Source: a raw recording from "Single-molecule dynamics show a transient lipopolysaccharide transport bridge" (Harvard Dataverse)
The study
The authors image bacteria (inferred to be live Escherichia coli) with one dye-labelled Lpt subunit (LptA, B, C, D or E). These proteins carry LPS from the inner to the outer membrane. Other recordings are for tracking, or involve induced LptC variants or LpxC inhibition.

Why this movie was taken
One of many lifetime recordings, used to measure how long spots last. Cells are untreated; no stimulus is recorded. Yellow to white: labelled LptC, the inner-membrane-anchored subunit (tag and dye unknown). Blue: cell bodies from one inverted phase-contrast still taken about 152 s earlier and repeated in every frame; it cannot show change and may be slightly offset. TIRF lights only the cell side next to the coverslip. 150 frames, 0.82 s apart (500 ms exposure, dark gaps between), 0 to 121.5 s, the start of a 240 s recording. Spot-rich 30.7 µm crop, 0.080 µm per pixel, lightly smoothed, static background subtracted, fixed contrast (brightest objects saturate), no bleach or drift correction. Spots are diffraction-limited and can vanish by bleaching, blinking or leaving the lit zone; some may be dye on the glass. Brightness and spot counts are not comparable between movies.

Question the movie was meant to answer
How long do individual LptC spots stay visible at one place in untreated cells, and do they move?

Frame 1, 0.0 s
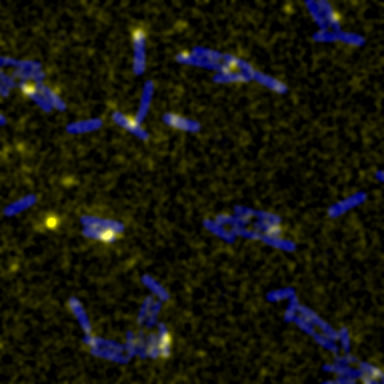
These rod-shaped bacteria, inferred to be E. coli, continually send LPS to their outer membrane. From other work, LptB2FG uses ATP to extract LPS from the inner membrane and pass it to LptC, which is anchored there by a single helix. LptC hands it to a periplasmic bridge of LptA, and LptD/E inserts it into the cell surface. An LptC locked into a complete bridge should be nearly immobile, because LptD sits in the stiff, crowded outer membrane. A free LptC should wander in the inner membrane and smear out during a 500 ms exposure. How long spots persist in one place therefore probes bridge lifetime, with bleaching setting an upper limit on what can be measured.

At the start, a minority of cells carry compact LptC signal, at one cell's pole, along another's body and at the edges of several clusters, while many cells show none above background. The brightest could hold several labelled molecules. One short cell has a broader haze, possibly mobile LptC blurred by the exposure or signal out of focus. The intense isolated spot lies outside any cell outline, so it is probably dye or debris on the glass rather than a working bridge. One frame cannot yet separate bound from mobile LptC.

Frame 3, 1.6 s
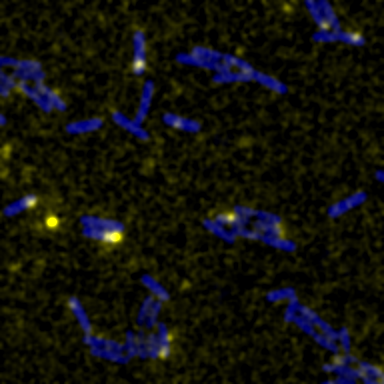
Most LptC signals inside cells fail to hold one place for even 1.6 s, which fits many of these molecules moving freely in the inner membrane rather than sitting in a bridge. In one isolated cell LptC stays at a pole for two frames and then shows near the opposite pole, about 2.4 µm away. One molecule crossing that in 0.8 s would be very fast: a single-helix protein in this membrane diffuses at about 0.4 µm²/s [PMC4276291], or some 0.8 µm along the cell in that time. A second LptC coming into view as the first was lost is therefore more likely. A shift of about 1.2 µm in the cell touching its neighbour in a T is easier to explain by diffusion, but identity is unproven there too. The T cell's signal is gone by 1.6 s, and the upper-right group's signals, which shift only 0.3–0.4 µm, are lost by then as well, through movement, blinking or bleaching.

A few signals linger: one appears near a small cell's pole at 0.8 s and is still there at 1.6 s, but about 0.35 µm further in, so it too may be moving. The spot outside cells stays put, so stage drift is not causing these jumps.

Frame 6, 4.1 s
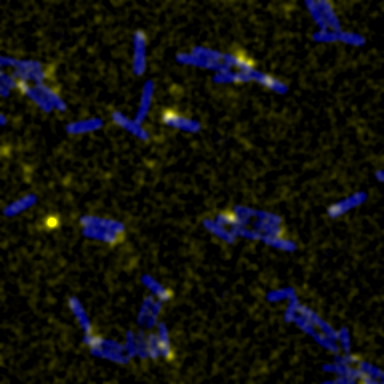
LptC keeps turning over at most positions within a few seconds, but one signal stays put long enough to be a candidate for a bridge-bound molecule. At the left of the central cluster, LptC holds the same place in every frame from 1.6 to 4.1 s. An LptC anchored through LptA to LptD would do this, though local confinement or replacement by a second molecule remains possible.

The isolated cell shows LptC near both poles at once at 2.4 s. This favours the earlier suggestion of two molecules over one very fast crossing. By 4.1 s only a faint signal remains at the upper pole. The small cell's polar LptC, which had seemed to linger, is already faint at 2.4 s. In the cell right of the T, LptC shows mid-body, then at a pole, consistent with diffusion or a new arrival.

At the end of the two-cell cluster, the bright signal dims progressively with little displacement, as expected if several labelled LptC molecules bleach or disperse in turn. That loss alone cannot be read as bridges coming apart.

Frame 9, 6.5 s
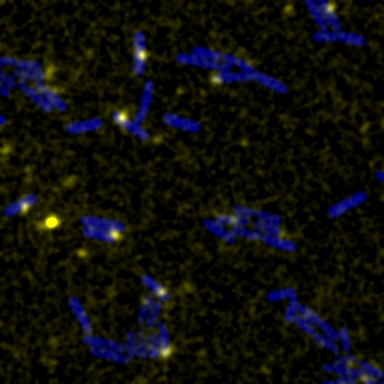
The best candidate for a bridge-bound LptC now reaches its end. At the left of the central cluster, LptC holds its place to within about 0.05 µm in every frame from 1.6 to 5.7 s, apart from one brighter frame at a nearly constant level, and is lost within a single frame by 6.5 s. A steady signal that ends in one step is what one molecule would give. That is about 4 s in place, but release from a bridge and bleaching would look the same here.

Elsewhere LptC still looks mobile. In the isolated upright cell, signal stretches along the body at 5.7 s, as expected if LptC diffuses during the exposure, then becomes a compact mid-body spot at 6.5 s. This could be capture, a brief pause or a different molecule. In the T cell, LptC shows at the junction, is missing for a frame, then appears about 1.4 µm away near a pole. In the cell to its right, it shifts inward, stays for two frames and vanishes.

The two-cell cluster brightens again at the same end, so permanent bleaching alone does not explain its earlier dimming; blinking, movement or a new arrival must contribute.

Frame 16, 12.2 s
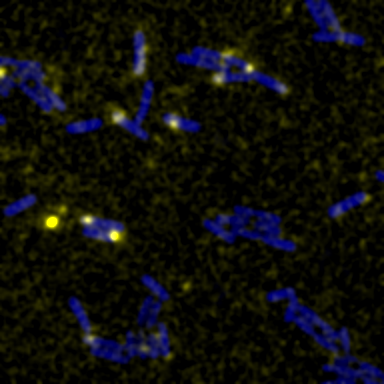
LptC still mostly passes through positions rather than holding them. In the isolated upright cell, signal is lost at 7.3 s, reappears at 8.2 s, is bright near the upper pole at 9.8 s and gone at 10.6 s. It then shows at the lower pole at 11.4 s and smears along that half by 12.2 s, as expected for diffusion in the inner membrane, although one molecule's path cannot be traced.

The two-cell cluster goes nearly dark from 9.8 to 11.4 s, then shows LptC at both ends at once, so at least two molecules are present. The T cell's pole is likewise empty at 9.8 and 10.6 s and bright again at 11.4 s. Such returns suggest blinking, re-entry into the lit zone or new arrivals, so a vanished spot need not mean bleaching or bridge release.

In the upper-right group, LptC at the junction with the trailing cell becomes a new candidate for bridge binding: it is clear and fixed in place from 9.0 to 12.2 s, after fainter, less steady signal there at 7.3 and 8.2 s. Overlapping cells could also supply successive molecules.

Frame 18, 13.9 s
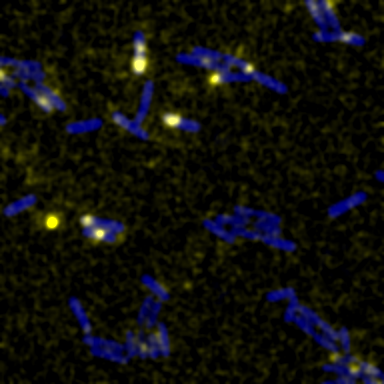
Bound-like and mobile LptC now appear side by side. At the junction in the upper-right group, LptC holds its position through 13.9 s. Its clear stay is now about 5 s, strengthening the case for a bridge, though confinement or successive molecules in overlapping cells remain possible.

In the two-cell cluster, LptC at one end stays put while signal at the other end splits into two spots at 13.0 s, then appears about 1.2 µm away by 13.9 s. One diffusing molecule that paused twice within an exposure, or two separate molecules, could produce this; the distance is reasonable for an inner-membrane protein.

The isolated upright cell's smeared signal resolves into two spots, and the lower one becomes much brighter. At least two labelled LptC molecules are likely. Slower motion, recovery from blinking or another arrival could explain the brightening, so it does not by itself show bridge assembly. The T cell's polar LptC weakens and shifts slightly inward, then is nearly lost.

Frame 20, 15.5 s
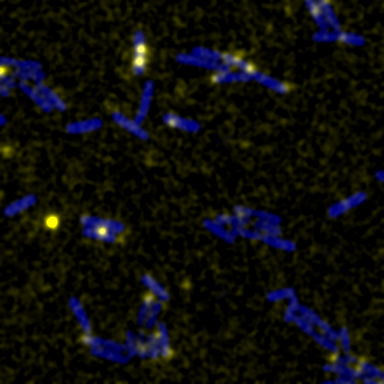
LptC at the upper-right group's junction still behaves like a bridge-bound molecule: it holds its place through 15.5 s. Its clear stay is now about 6.5 s, longer than the roughly 4 s seen in the central cluster. Overlapping cells still leave room for successive molecules.

The isolated upright cell now shows two compact LptC spots about 0.9 µm apart. The lower one shifts roughly 0.3 µm toward mid-cell by 14.7 s, then both stay nearly in place to 15.5 s. Slowing or capture would fit, but two frames are too few to call binding.

In the cell right of the T, LptC has kept one place near the pole since 12.2 s, a second bridge candidate and one with no overlapping neighbour. It dims strongly at 15.5 s but does not disappear, which suggests that a second molecule that had overlapped it was lost while the held one remained. In the two-cell cluster, the end spot is gone at 14.7 s while a second spot appears beside the mid-body one, about 0.9 µm away, then is lost; diffusion or a new arrival fits. In the central cluster, LptC shows clearly only at 14.7 s, consistent with a brief visit.

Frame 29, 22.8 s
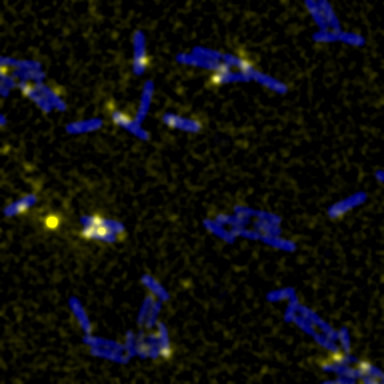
LptC in the isolated cell right of the T now makes the cleanest bridge candidate: one molecule's worth of signal has stayed at the same place near a pole from 12.2 to 22.8 s, about 10.6 s, while further signal repeatedly appears over or beside it. Those overlaps explain its brief brightenings, so bleaching is not needed for the dimming that follows each one. A bridge anchored in the stiff outer membrane would hold LptC this way while free LptC drifts past.

The LptC at the upper-right group's junction ends its stay. It is fixed to within about 0.05 µm from 9.0 to 22.0 s, roughly 13 s. A second signal appears about 0.4 µm beside it at 20.4 s, and by 22.8 s the held one is gone while the neighbour remains. The held molecule never visibly moved before it was lost, so this looks like bleaching or an abrupt departure beside a second molecule and does not show a freed LptC drifting away.

In the two-cell cluster, LptC is present near mid-body from 13.9 to 22.8 s, but the signal is brighter than one molecule should be. Neighbouring signal stretches away from it, shrinks back and separates into further spots, so several molecules probably share that site.

The isolated upright cell's paired spots are mostly lost by 16.3 s, weakening the idea of lasting capture there.

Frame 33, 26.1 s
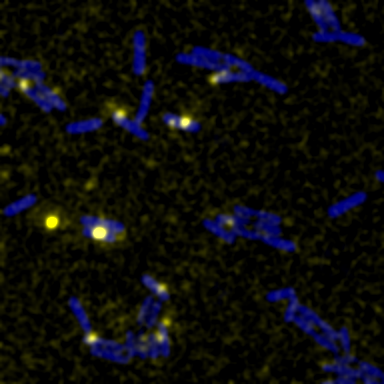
In the cell right of the T, bound-like and mobile LptC can now be told apart in one isolated cell. The held LptC keeps its place near the pole through 26.1 s, about 14 s after it settled, with position scatter of only about 0.05 µm along each axis. A second LptC appears near the opposite pole at 23.6 s, is missing at 24.5 s and is closer to mid-cell at 25.3 and 26.1 s. The contrast within one cell fits one LptC tied to the outer membrane and another free in the inner membrane.

Mid-body LptC in the two-cell cluster also remains, from 13.9 to 26.1 s, about 12 s. The signal brightens and broadens at 23.6 s, extends sideways at 24.5 s and then becomes compact again, slightly displaced. Additional mobile LptC probably overlaps it, so this is not one molecule's lifetime.

In the upper-right group, the signal that had flanked the junction shifts farther away by 23.6 s, fades and is gone by 26.1 s, as a mobile molecule would; because it was already beside the held one, it is no evidence of release. LptC at the group's lower edge stays near one place throughout this interval, wandering by about 0.3 µm, so confinement fits at least as well as a bridge. The isolated upright cell's LptC moves about 0.7 µm toward mid-cell by 24.5 s, then vanishes, consistent with diffusion.

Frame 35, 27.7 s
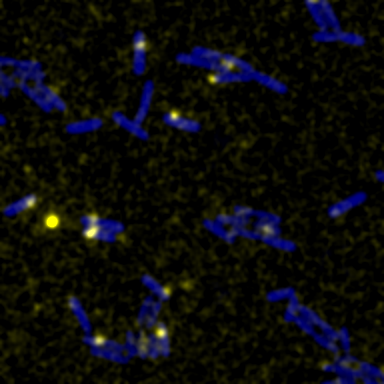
The long-held LptC in the cell right of the T lets go or is lost. It is still in place at 26.1 s, but at 26.9 s the held and mobile signals have given way to one between them, which is about 0.5 µm nearer the pole at 27.7 s. Release into the inner membrane would fit; so would bleaching of the held molecule while the mobile one carried on. Its stay, about 14 s, can be timed, but its cause of ending cannot.

The signal in the two-cell cluster also leaves its place, shifting to about 0.8 µm away by 27.7 s, while LptC in the neighbouring cell, roughly 1 µm across the cluster, is visible again. Slow diffusion of one or more molecules would fit, as would loss beside new arrivals.

At the lower edge of the upper-right group, LptC nearly disappears at 26.9 s and returns at almost the same place by 27.7 s. Blinking of a bound LptC could do this, but replacement could too, so this stay cannot be counted as unbroken.

The T cell's polar LptC fades and is lost, while the isolated upright cell and the short cell near the outside spot each gain LptC at 27.7 s.

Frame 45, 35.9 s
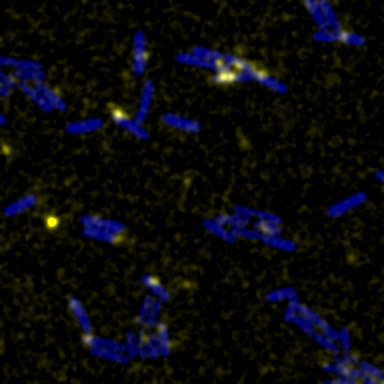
LptC's inner-membrane mobility shows best in the T cell, where signal goes back and forth rather than in one direction. It is near the junction at 30.2 s, missing at 31.8 s, near the pole at 32.6 s, back at the junction at 33.4 s, about 1.1 µm away near the pole again at 34.2 s, missing at 35.1 s and at that pole at 35.9 s. Steps of 1 µm per frame are within reach of a single-helix protein in this membrane, for which 0.4 µm²/s has been measured [PMC4276291]; successive molecules would look alike. In the left-hand group, LptC shifts about 1.2 µm between 30.2 and 31.8 s, also a reasonable membrane displacement.

The two-cell cluster loses most of its LptC by 31.8 s, ending its long occupancy without revealing whether bridges opened. The upper-right group instead gains several LptC spots by 35.9 s. Several molecules probably entered the lit zone or recovered from dark states; this is not evidence of new bridges.

The fixed spot outside cells loses about a third of its light in a single frame at 31.8 s without moving. One dye of several bleaching explains that better than a focus change, and it shows that a drop in brightness alone cannot time bridge release.

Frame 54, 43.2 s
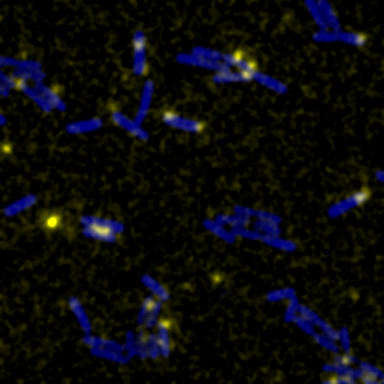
LptC's movement through the inner membrane shows in the isolated right-hand cell, nearly dark at 35.9 s. Signal appears in its lower half at 39.1 s, is about 0.5 µm nearer mid-cell by 40.8 s, smears along the body at 41.6 s and is at the upper pole at 42.4 and 43.2 s. One diffusing molecule covering roughly 1.7 µm would do this. At 42.4 s, however, fainter signal is still visible at the mid-body place, so either the molecule moved within the exposure or two molecules are present.

The two-cell cluster regains LptC: signal spreads across it, shows as two spots at 42.4 s, then as a bar by 43.2 s, fitting mobile molecules blurred during exposure.

The upper-right group's gain at 35.9 s is mostly lost by 37.5 s, so it was a passing visit or blinking. LptC near its junction is then steady from 40.8 to 43.2 s, a short-lived bridge candidate so far.

Between clusters, a fainter spot outside any cell outline appears at 36.7 s, stays fixed and fades after about 6 s, at 41.6–42.4 s. Probably dye on the glass, it shows that seconds-long immobility alone does not prove bridge binding.

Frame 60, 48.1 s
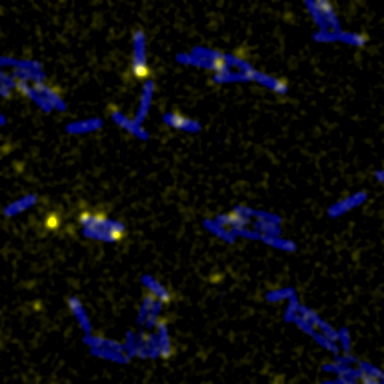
LptC in the two-cell cluster gathers and then redistributes, as expected when several inner-membrane molecules pass one another rather than sit in lasting bridges. Two spots persist to 44.8 s, signal intensifies from 45.7 s and is brightest at 47.3 s, then is lost within one frame as LptC appears at one end and along the opposite edge, about 1–2 µm away. Chance overlap followed by diffusion is plausible, but bleaching or blinking beside new arrivals would look the same, and the brightening need not mean bridge assembly.

At the upper-right junction, LptC held its place only from 40.8 to 43.2 s. At 44.0 s the bright signal is about 0.8 µm away, where a second LptC had already been visible, and by 44.8 s both are gone, so that bridge candidate was brief.

In the isolated upright cell, LptC shifts about 1.2 µm toward the lower half by 44.0 s and fades. LptC then holds the lower pole from 46.5 s. Its brightening at 48.1 s, as a separate upper-pole signal disappears, could reflect slowing, blinking or another molecule arriving, so capture remains unproven.

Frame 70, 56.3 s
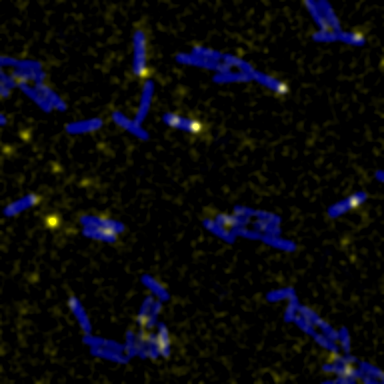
LptC in the trailing cell of the upper-right group may be caught in the act of becoming bound. Signal wanders by about 0.5 µm near the cell's free pole from 48.1 to 51.4 s, comes and goes, and from 54.6 s sits at one fixed point with steady brightness. Diffusion followed by capture in a bridge would do this, but three frames in place, at 54.6, 55.4 and 56.3 s, are still too few to say.

LptC at the isolated upright cell's lower pole has now stayed near that pole from 46.5 to 56.3 s, almost 10 s. Its brightness fluctuates strongly until 53.8 s, then falls to about half, and it wanders by 0.1–0.2 µm, so more than one molecule probably occupied the pole at first. A second LptC shows higher in the same cell at 53.8 s and is gone by 56.3 s, so lingering and passing molecules probably coexist.

In the isolated right-hand cell, signal smears along the body at 50.6 s and is a compact spot at 56.3 s, fitting diffusion then a pause or a new arrival. The two-cell cluster keeps reshuffling LptC, brightening along one edge at 52.2 and 54.6 s before mostly fading, so no single stay can be timed there.

A spot on bare glass between clusters, fixed since 41.6 s, is lost after 53.8 s. Its roughly 12 s in place, probably as dye on glass, again warns that dwell alone cannot prove binding.

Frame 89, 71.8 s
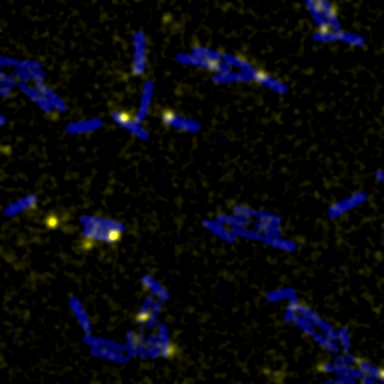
LptC at the free pole of the upper-right group's trailing cell completes the clearest bridge-like stay so far. It holds one point from 54.6 to 61.2 s, about 6.5 s, with constant brightness and position scatter of only about 0.02 µm, as still as dye stuck to glass. At 62.0 s it dims and signal is about 0.2–0.3 µm away, lingering near the pole to 63.6 s. Release from a bridge followed by slow movement would fit, and so would bleaching beside a second molecule.

LptC at the isolated upright cell's lower pole remains until 60.3 s, about 14 s after it settled, and is lost by 61.2 s. Its fluctuating brightness and wandering make it a weaker candidate despite its length. Signal higher in the cell, already present at 58.7 s, then dominates and smears along the body at 69.3 s, so bleaching beside other mobile molecules fits as well as release.

In the cell right of the T, LptC shows near one pole until 61.2 s, mid-body at 63.6 s and at the opposite pole by 71.8 s. This suits diffusion, although the early two-spot signal prevents assigning one path.

At the lower edge of the bottom cluster, LptC recurs at nearly one place from 61.2 to 71.8 s with varying brightness, a possible site of successive visits. In the top-right pair a new fixed signal appears at 69.3 s. The isolated right-hand cell's compact spot is gone by 58.7 s, so it was only a brief stop.

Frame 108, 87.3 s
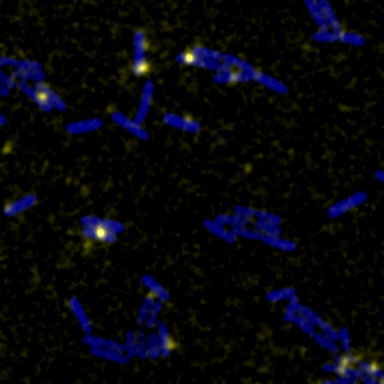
LptC now crosses whole cells in the inner membrane. In the T cell, signal leaves one pole at 72.6–74.2 s, is lost for two frames, holds at the junction from 76.7 to 78.3 s and shows faintly at the opposite pole at 79.9 s, about 2.2 µm in all. The short cell beside the outside spot shows a similar pole-to-pole sequence by 80.7 s, and the cell right of the T another, from 78.3 to 81.5 s, after LptC lingers near its first pole. Three ordered traverses favour diffusion over repeated chance arrivals, though gaps leave identity unproven. At 0.4 µm²/s, measured for a single-helix protein in this membrane [PMC4276291], such distances in several seconds are expected.

Bound-like LptC persists alongside. Where two cells meet in the top-right pair, signal seen from 69.3 s is present in every frame to 85.6 s, about 16 s, and is lost at 86.4 s. It moves no more than dye on glass and stays at a single brightness level, as one molecule in a bridge would, though dye stuck beneath the cell tip would look the same. The bottom cluster's edge signal vanishes after 81.5 s but returns nearby at 87.3 s, suggesting blinking or successive visits.

The fixed outside spot loses all its remaining light in one frame, between 82.4 and 83.2 s, while cellular LptC stays sharp, so bleaching or detachment is likelier than defocus.

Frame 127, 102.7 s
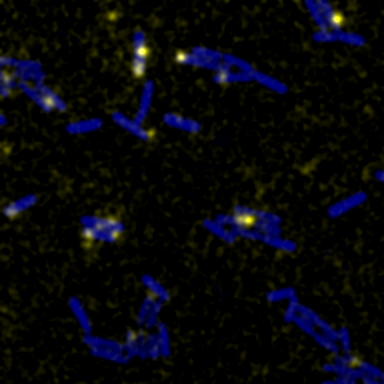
LptC keeps moving through the inner membrane with only short holds over this interval. In the cell right of the T, signal shifts about 0.9 µm toward one pole by 89.7 s, is missing from 92.1 to 94.6 s, then holds one place mid-body from 95.4 to 97.8 s and is about 0.5 µm the other way at 100.3 s. Undirected diffusion with pauses would do this, though several molecules may contribute. The isolated upright cell goes dark at 92.1 and 97.9 s but each time regains two spots, so dark states, re-entry or new arrivals keep replenishing the visible LptC.

LptC at the free pole of the upper-right group shows at 93.8 s, is absent at 94.6 s, and is then seen there from 97.0 to 102.7 s while brightening, a new candidate for binding. The bottom cluster's edge signal recurs from 87.3 to 89.7 s and again from 93.8 to 96.2 s, then is lost.

A faint spot on bare glass has kept its place since the opening frame, now more than 100 s, with fluctuating brightness. It is probably dye. The 10–16 s cellular stays are all shorter, so dye of this kind can outlast them; but other glass spots went dark after 6–13 s, so bleaching could still end a stay.

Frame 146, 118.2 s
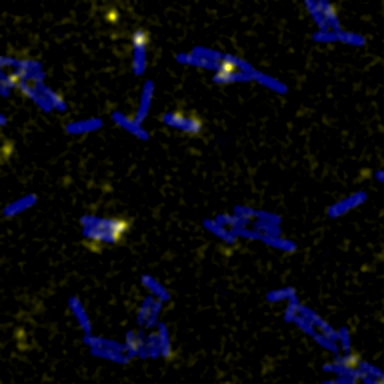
LptC at the upper-right group's free pole ends its stay in a way that resembles release. It holds there to 103.6 s, about 7 s, nearly vanishes at 104.4 s, returns within 0.3 µm at 105.2 s, is bright about 0.6 µm inward along the cell at 106.8 s and is lost at 107.6 s. A molecule leaving a bridge and diffusing would do this, as would a second molecule arriving as the first bleached.

At the right edge of the bottom cluster, signal appears by 107.6 s, remains through 115.8 s and is displaced or gone by 118.2 s. That is about 8 s, but it wanders over roughly 0.5 µm, so confined movement or successive molecules fits at least as well as one rigid bridge. In the isolated upright cell, bright LptC likewise drifts slowly around mid-to-upper body, within about 0.5 µm, from 102.7 to 108.4 s. It then smears along the body at 110.9 s, and signal below mid-cell at 115.8 s gives way to the upper pole, about 1.6 µm away, by 118.2 s; diffusion or replacement would do this. The two-cell cluster's mid-body signal lingers from 110.9 to 115.8 s before LptC gathers at one end.

A fixed spot on bare glass roughly doubles in brightness in one frame at 118.2 s, as if a second dye at the same place switched on, so brightening in place need not mean LptC was captured.

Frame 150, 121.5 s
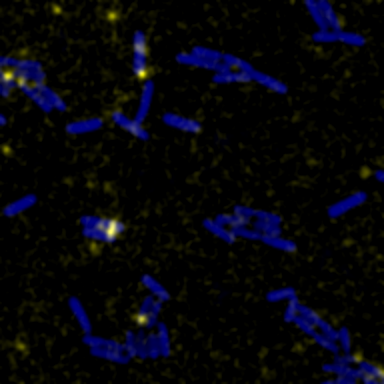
LptC ends this excerpt as it began, mostly mobile in the inner membrane with few holds. In the upper-right group, bright signal stays near the middle of the group to 119.1 s, appears about 1.5 µm away at 119.9 s, holds there for two frames and is lost, as a diffusing, pausing molecule or a replacement would. The isolated upright cell goes nearly dark at 119.9 s, then shows mid-body LptC and finally lower-pole signal beside dimmer signal above, so at least two molecules are likely. The two-cell cluster moves its brightest signal from one end to the other and partly back.

The bottom cluster's edge LptC brightens again at 119.1 s, so its apparent loss at 118.2 s was not a final end; blinking fits. LptC in the lower-right group stays near one place through 121.5 s, dimming, its dwell cut off by the clip.

Across the excerpt, brief visits coexist with stays of about 4–16 s, several of them as still as dye on glass. Some glass spots last far longer and others end as soon, so bleaching is not a fixed limit but cannot be excluded for any one stay, and bridge lifetime remains unresolved. The LptC signal in cells has fallen by roughly a third to a half since the start, as expected if labelled molecules bleach gradually.

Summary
In these rod-shaped bacteria, inferred to be E. coli, LptC receives LPS from LptB2FG at the inner membrane and passes it to an LptA bridge leading to LptD/E. That is known from other work. A bridge should hold LptC nearly still, as linking another inner-membrane protein, TolA, to an outer-membrane protein does [PMC5852019], while free LptC should diffuse.

In this movie most LptC signals visited positions briefly, smeared or shifted within cells. Signals crossed about 2 µm in the T cell, the short cell and the cell right of the T (roughly 70–82 s), as expected for diffusion. A minority stayed. The stillest were at the left of the central cluster for about 4 s (1.6–5.7 s), at the upper-right junction for about 13 s (9.0–22.0 s), at the free pole of that group's trailing cell for about 6.5 s (54.6–61.2 s) and in the top-right pair for about 16 s (69.3–85.6 s). In the isolated cell right of the T, LptC held one place for about 14 s (12.2–26.1 s) while a second LptC moved in the same cell. Two other long occupancies, in the two-cell cluster (13.9–26.1 s) and at the isolated upright cell's lower pole (46.5–60.3 s), wandered or fluctuated and probably involved several molecules. LptC signal kept returning to cells until 121.5 s, though it fell by roughly a third to a half, with no evident trend toward binding or movement, as expected for untreated cells.

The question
Partly. LptC signals do move: about seven in ten detections in cells lasted a single frame at one place, and only about 4% lasted 4 s or more, up to about 16 s. The frames at 0–1.6 s show the rapid turnover, those at 12.2–26.1 s the best long stay in an isolated cell, and those at 54.6–61.2 s the steadiest single-molecule-like stay. Identity across gaps is unproven, so these are occupancy times. Bridge lifetime is not answered. Spots on bare glass give an internal comparison: several lasted only 6–13 s, but others lasted about 40 and 82 s and one the whole 121.5 s. Some of the long-lived ones may hold several dyes. Bleaching therefore need not have ended the 10–16 s stays, but it may have, and blinking and successive molecules also shorten or lengthen apparent stays. In another LptC recording, where cells are not outlined, some spots stayed for 50–100 s, so the longest stays here may not be an upper limit.

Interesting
Several of the held LptC molecules lay still to within 0.02–0.05 µm, the same as dye on glass, whereas other long occupancies wandered by 0.1–0.5 µm. Two kinds of lingering may exist: LptC tied through a bridge to the outer membrane, and LptC slowed or confined in the inner membrane. Confidence is moderate that the difference is real and low about its cause. Sort stays by position scatter, then repeat with LptC unable to bind LptA; the still class should disappear.

The 2 µm traverses took about 3–11 s. That is ordinary for an inner-membrane protein with one helix: a model protein of that kind diffuses at 0.4 µm²/s [PMC4276291], or about 1.6 µm along a cell in 3 s. Some LptC may therefore move apart from the larger LptB2FG complex. Confidence is low, because I picked out the longest paths and identity is unproven. Track at shorter intervals, with LptB or LptF labelled in a second colour.

Visible LptC is close to all-or-none among cells. The isolated upright cell shows a clear spot in 122 of 150 frames, the upright arm of the T in none, and the cell left of the T only weak signal near 115 s. Touching neighbours in the same cluster can differ as sharply. Uneven labelling, expression or glass contact could explain this. The difference is clear, its cause unknown. Measure total LptC per cell with a fused fluorescent protein alongside the dye.

